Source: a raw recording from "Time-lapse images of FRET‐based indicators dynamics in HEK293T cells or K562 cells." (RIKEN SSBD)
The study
Clustered protocadherins are cell-surface adhesion proteins involved in neuronal self-recognition. The dataset tests FRET indicators of their binding between cells, comparing original with optimized linkers and matched with mismatched pairs.

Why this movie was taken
It is one of several acceptor-photobleaching recordings of single donor-acceptor contacts. Live HEK293T cells, co-cultured for 24 h: one population carries mouse γB2γA3 chimera (γB2 with EC2-EC3 from γA3) with donor mTurquoise2 in EC1, the other γB2 with acceptor Venus in EC5. Both lack the intracellular domain and have optimized linkers. Top, cyan: donor, 405 nm excitation. Bottom, yellow: acceptor excited directly at 515 nm, not a FRET channel. Same 27.6 x 7.2 µm field in both; 0.046 µm per pixel after 3x enlargement and light smoothing. One confocal plane, 60 frames, about 1.04 s apart, 0 to 61.2 s. Between frames 10 (9.3 s) and 11 (10.5 s) a 515 nm pulse was aimed at an undrawn 2.8 µm circle, about 29% from left and 54% from top of each panel. Fixed contrast per channel; no drift or fading correction; brightest acceptor pixels saturate.

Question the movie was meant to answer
Does donor intensity in the targeted spot differ before and after the acceptor bleaching pulse for this protocadherin pair?

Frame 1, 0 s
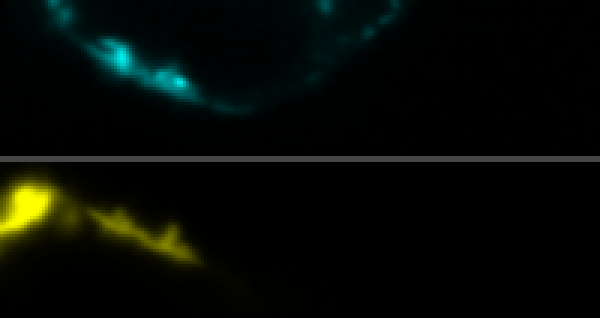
Two HEK293T cells meet here, each displaying an engineered clustered protocadherin. In other structural work, these proteins bind across a contact as antiparallel dimers, EC1 facing EC4 and EC2 facing EC3, and pairing is highly selective for isoform. In neurons this matching supports self-recognition. The γB2γA3 chimera keeps γB2's EC1 and EC4 but presents γA3's EC2-EC3 to an intact γB2 partner, so the central interface should be mismatched. Without intracellular domains, the proteins mainly report extracellular binding.

The donor cell's mTurquoise2 marks its curved membrane unevenly: faint and punctate along the free side, but concentrated in two patches where it meets the acceptor cell. Venus follows the same stretch, with small projections near both patches, so both proteins occupy one contact. The much brighter, saturated Venus mass beside it is probably a protein-rich fold or internal pool of the acceptor cell.

Shared location alone does not show binding: folded membranes or passive trapping could also concentrate both. If EC1 and EC5 lie within nanometres, Venus drains energy from mTurquoise2, and destroying Venus at the lower patch should brighten the donor there. This is the unbleached state, so energy transfer cannot yet be judged.

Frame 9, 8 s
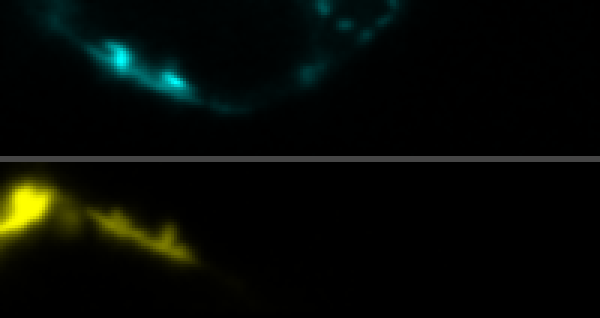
The donor cell is rearranging its protocadherin-bearing membrane even before the pulse, while the contact as a whole holds its place. In the lower, soon-to-be-targeted patch, mTurquoise2 stays in two lobes until about 7 s, then by 8 s is gathered into one more compact spot with a brighter peak. The patch's total donor signal stays within about 2%, so this is protein or folded membrane redistributing inside the patch rather than new protein arriving. Venus keeps nearly the same outline and loses only a few percent to imaging, so acceptor loss cannot explain the sharper peak. The upper patch is also slightly brighter.

Elsewhere in the donor cell, a spot emerges near the free membrane at about 3 s and persists, another appears inside by 7 s, and one near the upper end of the contact side shifts and fades. These are probably trafficking vesicles moving through the plane. The target's peak is therefore a poor baseline, because it follows local folding, whereas its summed donor signal is steady enough to reveal a change of several percent.

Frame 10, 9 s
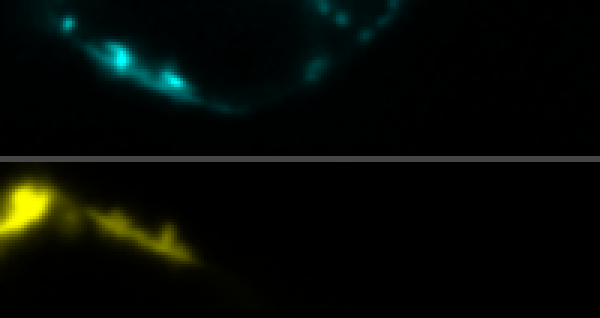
The donor cell starts one small mTurquoise2 carrier inward while its protocadherin-rich contact stays put. The spot that had lingered beside the free membrane stretches about half a micrometre toward the cell interior within this second, as a vesicle pulled off by a motor would. A second interior spot near the free side shifts by roughly 0.3 µm. One step cannot separate motor transport from diffusion. A compact donor spot also appears near the membrane just beyond the upper end of the contact, where only diffuse signal lay before. The Venus signal shows no matching new spot, so this is probably a donor-cell vesicle, or a small membrane fold, entering the focal plane rather than a new adhesion forming. It could be the structure that faded there earlier, now returning.

Both donor patches at the contact hold their shape, with total signal changing by about 1%, and Venus is unchanged along it. The targeted lower patch has therefore settled, at least briefly, after its earlier compaction. This is the last frame before the pulse, with the acceptor intact, and the closest reference for any donor rise.

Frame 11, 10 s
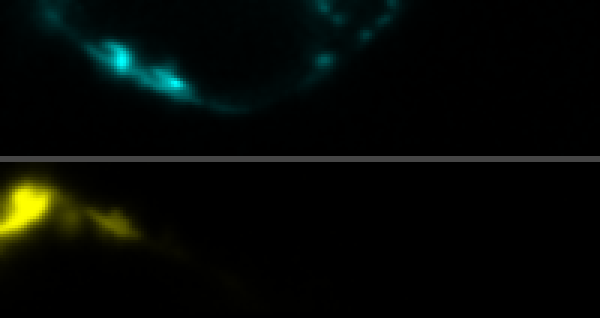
The pulse has destroyed about 90% of Venus fluorescence in the lower patch, so most acceptor there can no longer drain energy from mTurquoise2. The γB2 proteins carrying it are probably still present, since bleaching damages the chromophore rather than necessarily breaking adhesion. The upper patch dims by roughly a quarter on its side facing the target and hardly at its far end, so the edge of the pulse explains it better than exchange with bleached protein.

The donor patch gains about 6 to 7% in total at the same moment, well above its usual flicker of about 1%, while its compact spot spreads into an elongated band with a peak no clearly brighter. The gain lies mainly on the side toward the upper patch, and the far edge gains nothing although its Venus is equally lost. Weak energy transfer could produce such a step, but membrane rearrangement in the same second, or direct activation of the donor by the pulse, could also do so; cyan proteins without any acceptor can brighten 10 to 15% after yellow-exciting light (PMC3072413). Matched γB2 pairs in this dataset rise 22 to 26% at once, so any transfer here is much smaller. The unbleached upper patch's donor holds steady.

The donor spot beyond the contact vanishes within one frame, supporting a passing vesicle or fold.

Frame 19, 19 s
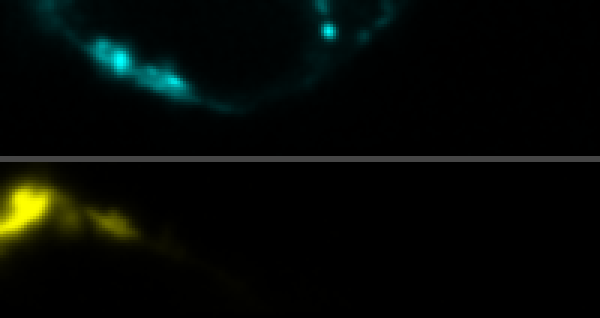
The acceptor cell returns almost no Venus to the bleached stretch: about two percentage points come back within a second or two, then the trace stays near 12% of its pre-pulse level to 19 s. The border with the unbleached upper patch also stays sharp, so little γB2 crosses it even though a bright pool lies directly beside it. Freely diffusing membrane proteins often refill a region this size within seconds. This suggests that most γB2 is held in place by packing, cis contacts or membrane folds.

With the acceptor still absent, mTurquoise2 in the lower patch keeps its elongated form. About half of its small step fades within several seconds, leaving the bleached stretch about 3% above its pre-pulse level. The unbleached upper patch meanwhile rises by more than that, as its outer part alternates between loop and lobe like a mobile membrane fold. A lasting gain of this size therefore cannot be assigned to energy transfer.

A donor vesicle travels inward from the free membrane at about 0.4 µm/s, appearing much brighter by 13 s. It then moves about 1.2 µm farther inward by 16 s and comes back about 0.7 µm by 19 s, which fits bidirectional motor transport, while focal movement could contribute to the brightening.

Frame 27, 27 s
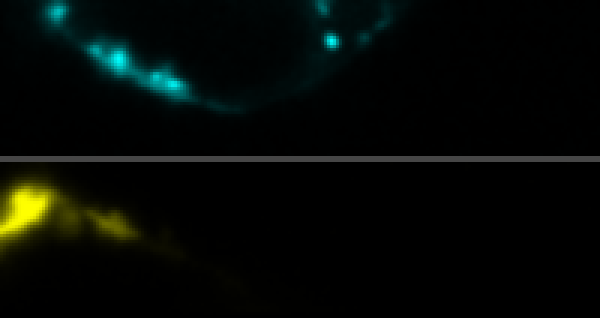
The donor cell keeps reshaping its contact membrane and moving small carriers, while Venus in the lower patch barely recovers. About 17 s after the pulse only the same faint acceptor trace is visible, which further supports γB2 being held in place or having little unbleached protein to replace it.

With its acceptor still depleted, mTurquoise2 in that patch redistributes from a band into two lobes by 26 to 27 s, without clear overall brightening. It was also two-lobed before the pulse, so this probably reflects membrane folding rather than release from energy transfer. The unbleached upper patch remodels too, its outer lobe shrinking, although Venus there changes little.

Beyond the upper end of the contact, diffuse donor signal thickens from 22 s, and a compact spot comes into view along the membrane by 26 s. Venus shows no counterpart, again favouring a donor vesicle or fold. The bright interior vesicle drifts about 0.5 µm toward the donor cell's lower margin, quickly at first and then slowly, as if becoming tethered or confined.

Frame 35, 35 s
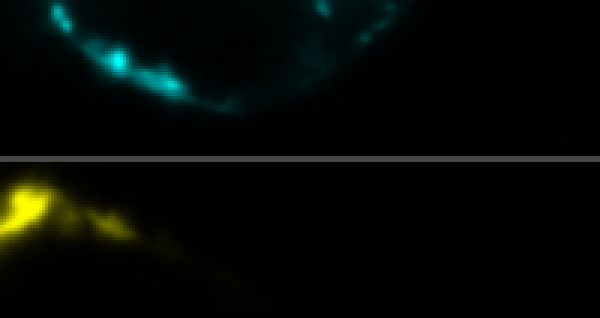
The donor cell loses its bright interior vesicle from view in this interval, while acceptor loss at the targeted patch persists. The vesicle creeps slowly until 31 s, then broadens and dims by 32 s and leaves only faint haze near the membrane by 34 s. Movement out of the focal plane best fits this abrupt blurring. Fusion with the plasma membrane could also disperse its protocadherin, and because mTurquoise2 is relatively acid-resistant, no pH flash would be expected to reveal it.

A much fainter donor structure runs along the lower membrane toward the contact from 32 s, covering about 1.7 µm in 3 s, a speed compatible with motor transport, and stops near the lower end of the contact by 35 s.

In the bleached patch, the two mTurquoise2 lobes persist to about 32 s and merge back into a band by 33 s, while the patch's total donor signal slips by about 4%. Venus still does not visibly refill, so this loss is not acceptor returning. It probably reflects donor fading or membrane moving out of focus, and the reversible lobes support membrane remodelling rather than release from energy transfer. The spot beyond the contact's upper end stretches along the membrane from 31 s, again without a Venus counterpart.

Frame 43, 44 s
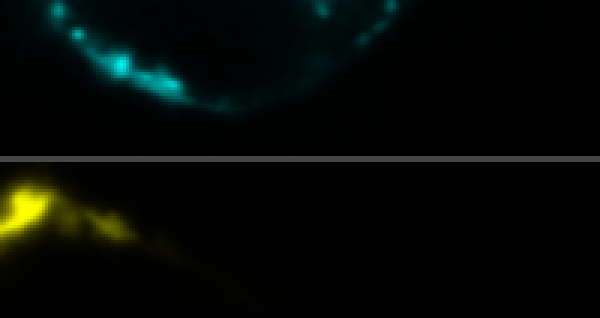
The donor cell separates a small protocadherin-bearing carrier, or a pinched membrane fold, from the elongated structure beyond the contact's upper end. Its two joined lobes part by 38 s. One stays near the membrane while the other moves about 0.8 µm toward the upper patch in roughly 3 s, slows and blurs at 39 to 40 s, then reappears compact by 43 s after retreating about 0.4 µm. Venus shows no matching movement, so this is probably donor-side trafficking along the cortex. Two overlapping vesicles coming apart would look the same as fission.

More than 30 s after the pulse, the targeted patch still has only a faint Venus trace, so γB2 exchange remains very limited. mTurquoise2 there keeps its band shape with slight internal shifts and no delayed rise, still consistent with little detectable energy transfer. The upper patch's diffuse outer lobe narrows, again suggesting membrane remodelling. A spot on the free membrane also brightens by 43 s, probably a carrier entering the plane.

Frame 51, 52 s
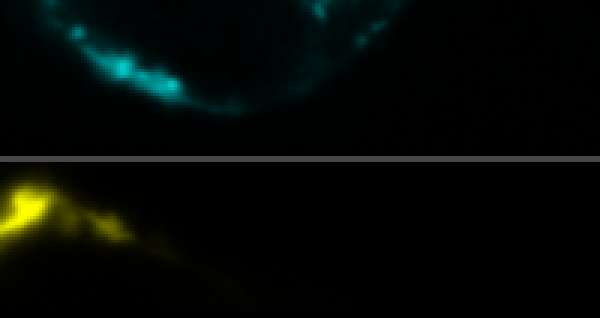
The donor cell loses one of the two separated structures from view while holding the other nearly still. The one nearer the membrane, beyond the contact's upper end, is compact at 44 s but only diffuse signal at 45 s. It probably left the focal plane or field; fusion with the membrane is possible. Its partner wavers within about 0.2 µm and dims, so its earlier run has given way to confinement, perhaps by tethering to the cortex. The free-membrane spot that brightened by 43 s slides along the membrane toward the edge of the view and is gone by 47 s, which fits a carrier or protein cluster moving along the cortex.

At the contact, the unbleached upper patch loses about 15% of its mTurquoise2 peak after 45 s, but its total signal holds within a few percent. The donor protein there is therefore spreading out, probably as a fold relaxes, rather than fading or being lost, and Venus shows no matching change. The targeted band keeps its shape, with its peak at the lower end and no delayed rise. Over 40 s after the pulse its faint Venus trace is unchanged, so γB2 replacement remains minimal.

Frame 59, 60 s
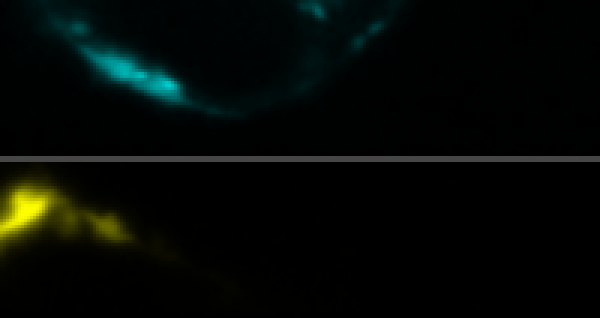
The donor cell keeps moving small protocadherin carriers while the contact itself creeps. Since the pulse, the targeted donor patch and the unbleached Venus edge have both shifted about 0.3 µm in the same direction, against about 0.1 µm for landmarks elsewhere. The two membranes thus probably move together, as attached or closely packed surfaces would. The confined structure beyond the upper end of the contact stays compact to 55 s, then dims and blurs by 57 s; a fainter spot remains in the same place, so it probably shifted out of focus rather than fused. A faint spot on the lower membrane creeps about 0.5 µm toward the contact by 56 s, then is lost.

The unbleached upper patch loses its mTurquoise2 peak between 59 and 60 s and flattens into a band, while its Venus is unchanged. Such donor swings probably reflect membrane folding or focus, and show how noisy small rises would be.

Some 50 s after the pulse, γB2 in the targeted patch remains largely unreplaced, and the donor in the bleached stretch is back at its pre-pulse level. The early gain did not last although the acceptor stayed destroyed. Any energy transfer by this mismatched pair is therefore small, and donor fading prevents a firm zero.

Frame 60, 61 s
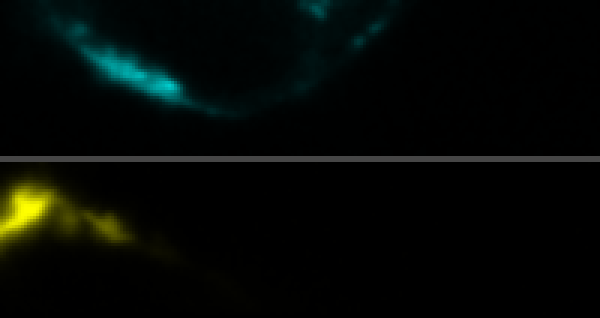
The contact does not change visibly beyond its usual flicker in this last second. The donor cell keeps the unbleached upper patch in its flattened form, with mTurquoise2 slightly dimmer and a faint bulge toward the cell interior. Venus there is unchanged, so this is probably continued small membrane folding or a focal shift rather than altered binding.

In the targeted lower patch, mTurquoise2 keeps its peak at the lower end with no late rise, and Venus remains a faint trace about 51 s after the pulse. The acceptor cell has therefore replaced very little γB2 there, although unbleached protein still lies next to it, which fits protein held at the contact.

The recording ends with no lasting donor increase; only the small step at the pulse could belong to acceptor loss. That agrees with weak or absent trans pairing when EC2-EC3 are mismatched, but cannot prove it: EC1 and EC5 could be poorly placed for energy transfer, and a small gain could be lost in the donor's fluctuations.

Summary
Clustered protocadherins bind across cell contacts through matched EC1-EC4 and EC2-EC3 interfaces, as known from structural work. Here a donor cell's γB2γA3 chimera meets γB2 on its neighbour, so the central EC2-EC3 interface should be mismatched. Both proteins share one contact at 0 s, with mTurquoise2 gathered in two patches. The donor cell was already rearranging this membrane by 8 s.

Between 9.3 and 10.5 s the pulse destroyed about 90% of Venus fluorescence in the lower patch. mTurquoise2 there gained 6 to 7% in total as it spread into a band, lost about half of that gain within several seconds, formed two clear lobes by 27 s, merged again by 33 s and was back at its pre-pulse level by the end. Venus stayed at about a tenth to 61 s, so little γB2 was replaced. The unbleached upper donor patch also remodelled, flattening by 60 s, and both membranes of the contact crept about 0.3 µm together. Meanwhile, the donor cell moved probable vesicles: one left the free membrane at 9 s, ran inward at about 0.4 µm/s and disappeared by 34 s, and a structure beyond the contact's upper end parted in two by 38 s.

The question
Only slightly and briefly. Across 9.3 and 10.5 s the summed donor signal in the target steps up 6 to 7%, against frame-to-frame flicker of about 1%. In the bleached stretch it stays 3 to 4% above its pre-pulse level to about 30 s and is level again by the end; a wider measuring area is back to baseline within about 10 s. Two matched γB2 recordings from this dataset rise 22 to 26% in the same step and stay up, so this assay can show strong energy transfer. Three other recordings of this mismatched pair step by about 1, 3 and 6%, then decline. This pair therefore shows little energy transfer, fitting weak or absent binding.

The answer is only partial. The small step coincides with a change of patch shape, and yellow-exciting light alone can brighten cyan proteins by 10 to 15% (PMC3072413; not tested there for mTurquoise2). Some Venus remained, and fading, focus and membrane movement could hide or mimic a small gain. Several contacts per pair and a donor-only bleaching control are needed.

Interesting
1. Both proteins lie along the same contact despite the mismatch and little energy transfer, and the two membranes creep together. Matching EC1-EC4 interfaces might hold them weakly, or folded, closely packed membranes could concentrate them passively. Confidence is low. A membrane dye and an EC1-EC4-disrupting mutant would separate these.

2. Bleached γB2 is barely replaced in about 51 s, although unbleached Venus persists in the adjoining upper patch and the border between them stays sharp. Matched recordings recover just as little, so trans matching alone does not explain the trapping. Cis packing or folds could; a related γB4 without its intracellular domain forms ordered arrays at HEK293 contacts (PMC11830823). Confidence in slow recovery is high, but low in its cause. Compare recovery at contacts and free membrane, with and without cis-interface mutations.

3. The donor cell's patches and small carriers keep changing without matching Venus changes. Part of the donor pool may therefore sit in vesicles or folds not bound to the acceptor, diluting any energy-transfer signal. Confidence is moderate, since focal shifts contribute. Surface-only labelling, endosomal markers and fast volumetric imaging would test it; nocodazole would test microtubule-based transport.

